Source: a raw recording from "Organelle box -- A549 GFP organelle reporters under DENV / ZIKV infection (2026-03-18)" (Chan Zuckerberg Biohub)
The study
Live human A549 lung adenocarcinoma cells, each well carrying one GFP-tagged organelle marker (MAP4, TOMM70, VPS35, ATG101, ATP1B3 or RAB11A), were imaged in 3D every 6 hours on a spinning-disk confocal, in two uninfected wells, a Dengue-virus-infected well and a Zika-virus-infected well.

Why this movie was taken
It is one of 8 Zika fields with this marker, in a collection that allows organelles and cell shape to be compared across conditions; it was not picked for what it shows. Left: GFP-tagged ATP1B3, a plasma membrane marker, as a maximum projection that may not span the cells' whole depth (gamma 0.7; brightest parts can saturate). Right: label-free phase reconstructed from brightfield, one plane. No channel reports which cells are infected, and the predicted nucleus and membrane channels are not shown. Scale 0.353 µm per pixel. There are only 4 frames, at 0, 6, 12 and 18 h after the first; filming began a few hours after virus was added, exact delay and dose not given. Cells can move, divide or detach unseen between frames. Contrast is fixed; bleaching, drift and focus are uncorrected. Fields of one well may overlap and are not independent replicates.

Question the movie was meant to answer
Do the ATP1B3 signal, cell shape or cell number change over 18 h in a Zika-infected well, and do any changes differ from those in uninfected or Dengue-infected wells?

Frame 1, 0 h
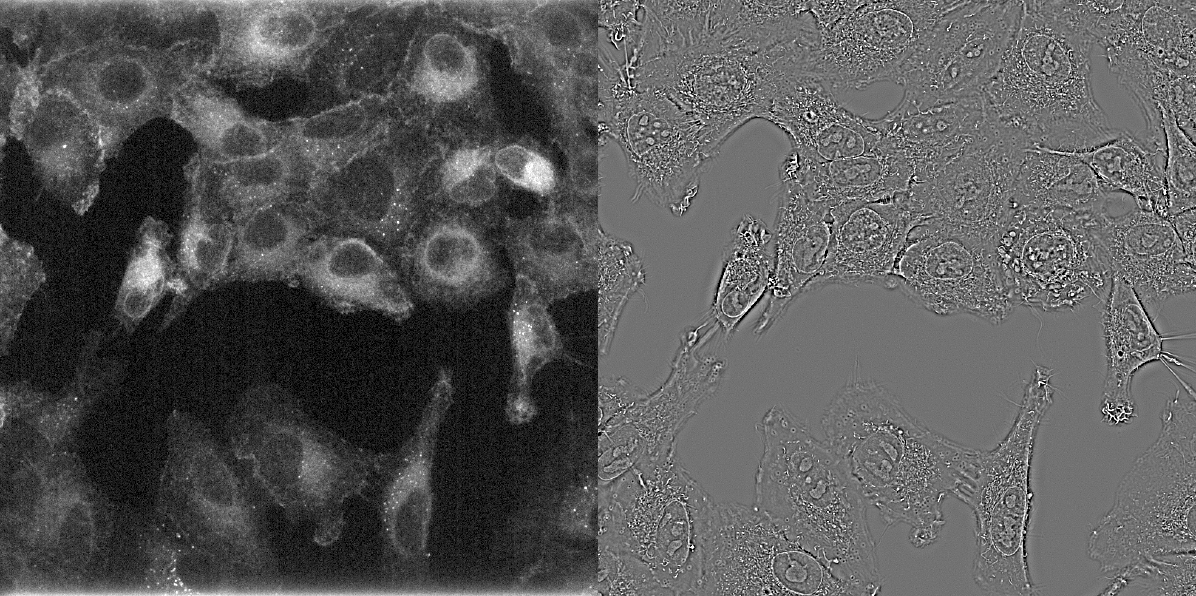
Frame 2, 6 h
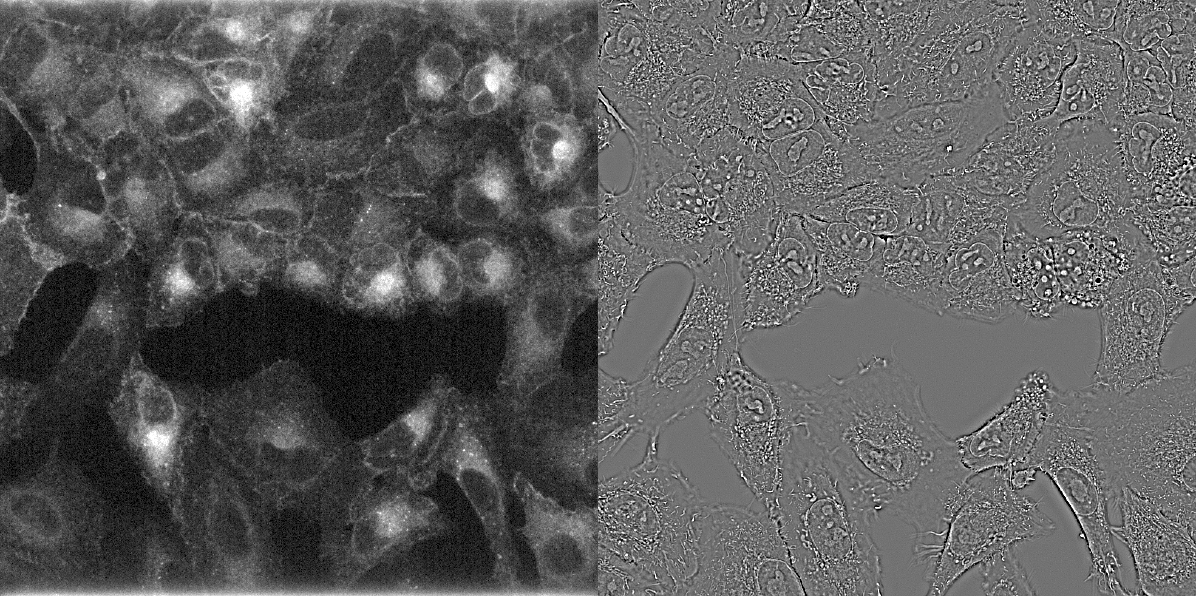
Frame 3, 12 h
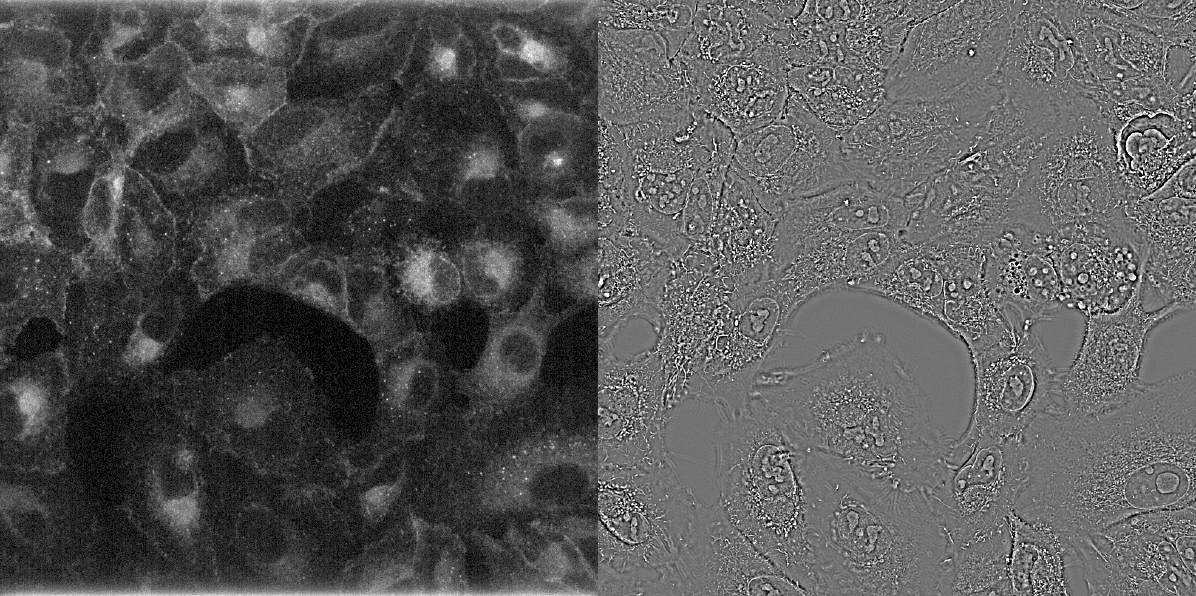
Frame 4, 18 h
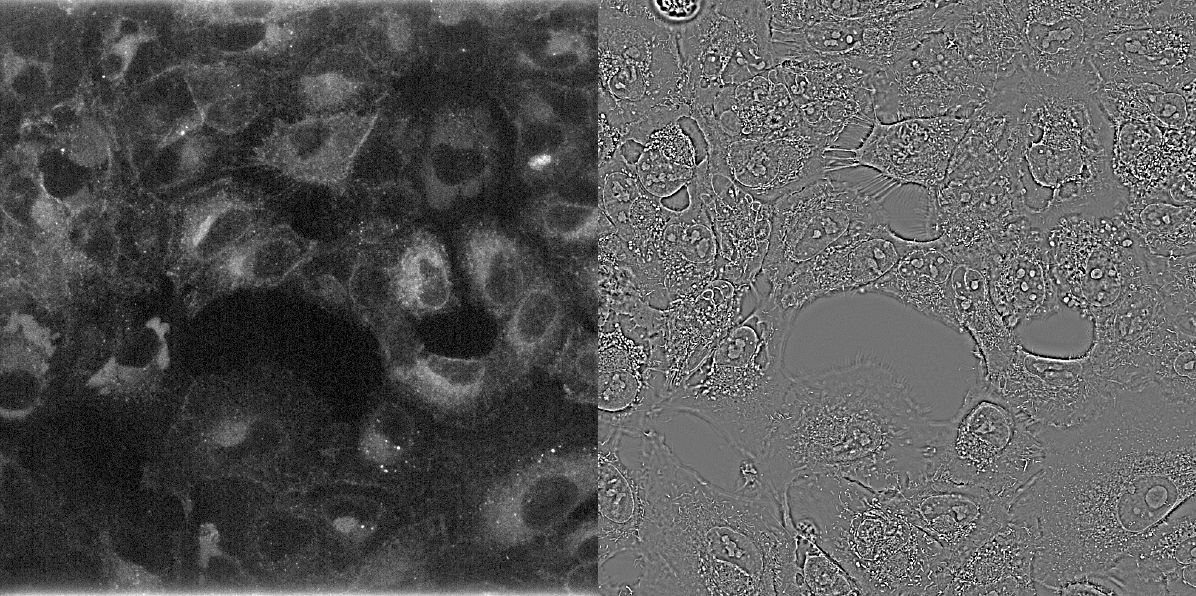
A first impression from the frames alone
ATP1B3 segregates into flat, sharply bounded, granule-free domains beside the nucleus. Seen: at 18 h several separate cells hold lobed or angular ATP1B3 patches with abrupt borders and even interiors, and the clearest are smooth, outlined areas in phase. The pools of 6-12 h are graded and brightest at the centre. At the left end of the main gap, a compact pool at 12 h is followed by lobed patches around the nucleus at 18 h. Known: Zika builds convoluted perinuclear ER, and excess ER membrane protein can also stack ER. Inference: the even fill and sharp edge suggest a change in membrane organization that excludes organelles, rather than simple crowding of Golgi or ER. Such domains were not recognized in the few uninfected and Dengue fields compared, but there is only one Zika well and no infection marker.

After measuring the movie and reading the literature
Smooth compartments beside nuclei late in Zika well
At the last time point, about ten cells across three fields of one Zika-infected well contain smooth, sharply outlined compartments, a minority of them bright for a sodium-pump subunit; none were scored in one Dengue and two uninfected fields, and they may be the swollen endoplasmic reticulum already known from Zika infection, though no marker here proves it.

The tests that would settle this cannot be run here: there is no ER marker, no infection marker and no z-stack. What follows is what two images per time point can show.

ATP1B3 is a sodium-pump subunit made in the endoplasmic reticulum (ER) and sent to the cell surface. At 6-12 h many cells hold a graded ATP1B3 pool beside the nucleus. At 18 h, four of the five cells the first reader named contain smooth, outlined compartments; the lower-left one is doubtful. The clearest, at the left end of the gap, has three lobes of 22-46 µm2 around its nucleus, nearly twice as bright as its granular cytoplasm and smoother in phase.

The claim of ATP1B3 segregation is narrower than first written. Only two of the four cells are clearly brighter in the smooth area than in their own granular cytoplasm. The upper-right cell is not (171 vs 163), its edge is 4.1 µm wide, and one crescent of the round cell is not enriched either. A pool at 12 h already had a sharp edge against the nucleus.

The compartments recur in both other Zika fields opened. In a shuffled gallery, 17 of 49 Zika objects and 0 of 15 Dengue or uninfected objects were scored positive; 16 of the 17 were at 18 h. They come from about 11 cells of one well, blinding was imperfect and the detector missed known examples. Only 5 of the 17 were at least 1.5 times brighter than their surroundings, and 4 were no brighter. Two automated counts did not separate conditions: the GFP one failed its positive control, and the looser phase one found Dengue overlapping Zika.

The likeliest explanation, at about even odds, is late ER remodelling. The nearest paper opened reviews ER-derived vacuoles in Zika infection, and pump beta subunit can be retained in the ER of alveolar epithelial cells. What is left as new is only ATP1B3 in a minority of such compartments.

Projection could have produced part of this. GFP is a maximum projection and phase one plane, so a fold or overlapping lamella could look like a filled domain, and clefts around round cells could look like vacuoles, as in ZIKV_8. The brightest lobes, about three times their surroundings, with matching phase outlines, are hardest to explain that way but not excluded. Packed ER membrane and dying-cell change also remain. The record does not mention this. Original z-stacks, blind scoring of all fields, and ER and viral co-staining would decide.

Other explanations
1. Folded or retracting surface, overlapping lamellae, or clefts around rounding cells (about 0.28). The deciding z-stack test cannot be run. For: GFP is a maximum projection and phase one plane; lobes lie in contracting or rounding cells; the ZIKV8 crescent (90,146) encircles a round cell with GFP 69-120, like its surroundings; most compartments are not enriched. Against, for the brightest lobes only: lobe (a) is about three times its surroundings (337 vs 95), abuts the nucleus, and true gaps are GFP-dark (40-57). Likely true of some crescents.
2. Packed ER membrane (OSER-like stacks or Zika convoluted membrane) rather than swollen lumen (about 0.12). For: even, bright fill in (a) and (b). Against: several separate lobes, many objects dim; the published Zika matrix is a dense crescent. GFP resolution cannot separate membrane from lumen.
3. Dying-cell or crowding change unrelated to Zika (about 0.1). For: cells are contracting and denser at 18 h; no infection marker; only one Zika well. Against: none scored in 13 objects from 18 h comparison fields.
4. Saturation, drift, splice: very unlikely, since GFP and phase share outlines within one frame.

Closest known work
NEAREST OPENED: PMC6971992 (passages), review: Zika makes extensive ER-derived vacuoles with paraptosis-like death (citing Monel 2017, which I did not find or open) and convoluted membrane. Same: large ER-derived compartments. Differs: no ATP1B3. Left as new: only the presence of ATP1B3-GFP in a minority of such compartments, if they are ER at all.
PMC7508361 (opened, passages): vacuolization and ER development by EM in Zika-infected myoblasts at 48 h. Different cell, time, marker.
PMC9555206 (opened, passages): membrane-bound vacuoles in Zika-infected neural progenitors, 9-72 h. Different cell, marker.
PMC7708840 (opened, passages): dense crescent-shaped ER matrix in Zika-infected U87 cells. Similar position, different texture.
PMC9640912 (opened, passages): perinuclear ER signal rises in live Dengue-infected cells over 20 h. No smooth lobes in passages read.
PMC7073107 (opened, passages): Na,K-ATPase beta retained in the ER of alveolar epithelial cells under high CO2, with A549 among the cells used. No virus.
PMC7363852 (not opened): Na,K-ATPase inhibitors block Zika replication.
PMC2737311, PMC8430881 (not opened): stacked ER induced by membrane proteins, basis of the OSER rival.

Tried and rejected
Automated sharp-and-flat GFP blob count: no difference between conditions and it failed on known lobes, so uninformative. Phase-smooth blob counts: also catch lamellae, nuclei and slivers, scale with phase texture (which rises with time in every movie), and DENV overlaps Zika. First shuffled gallery was too permissive (182 objects, 72 displayed) and not scored. First detector run printed nothing and was rerun (then 21). The idea that every smooth area is enriched in ATP1B3 was rejected. The five opens were spent, so ZIKV_3, DENV_1, uninfected2_5 and uninfected1_6 are untested.

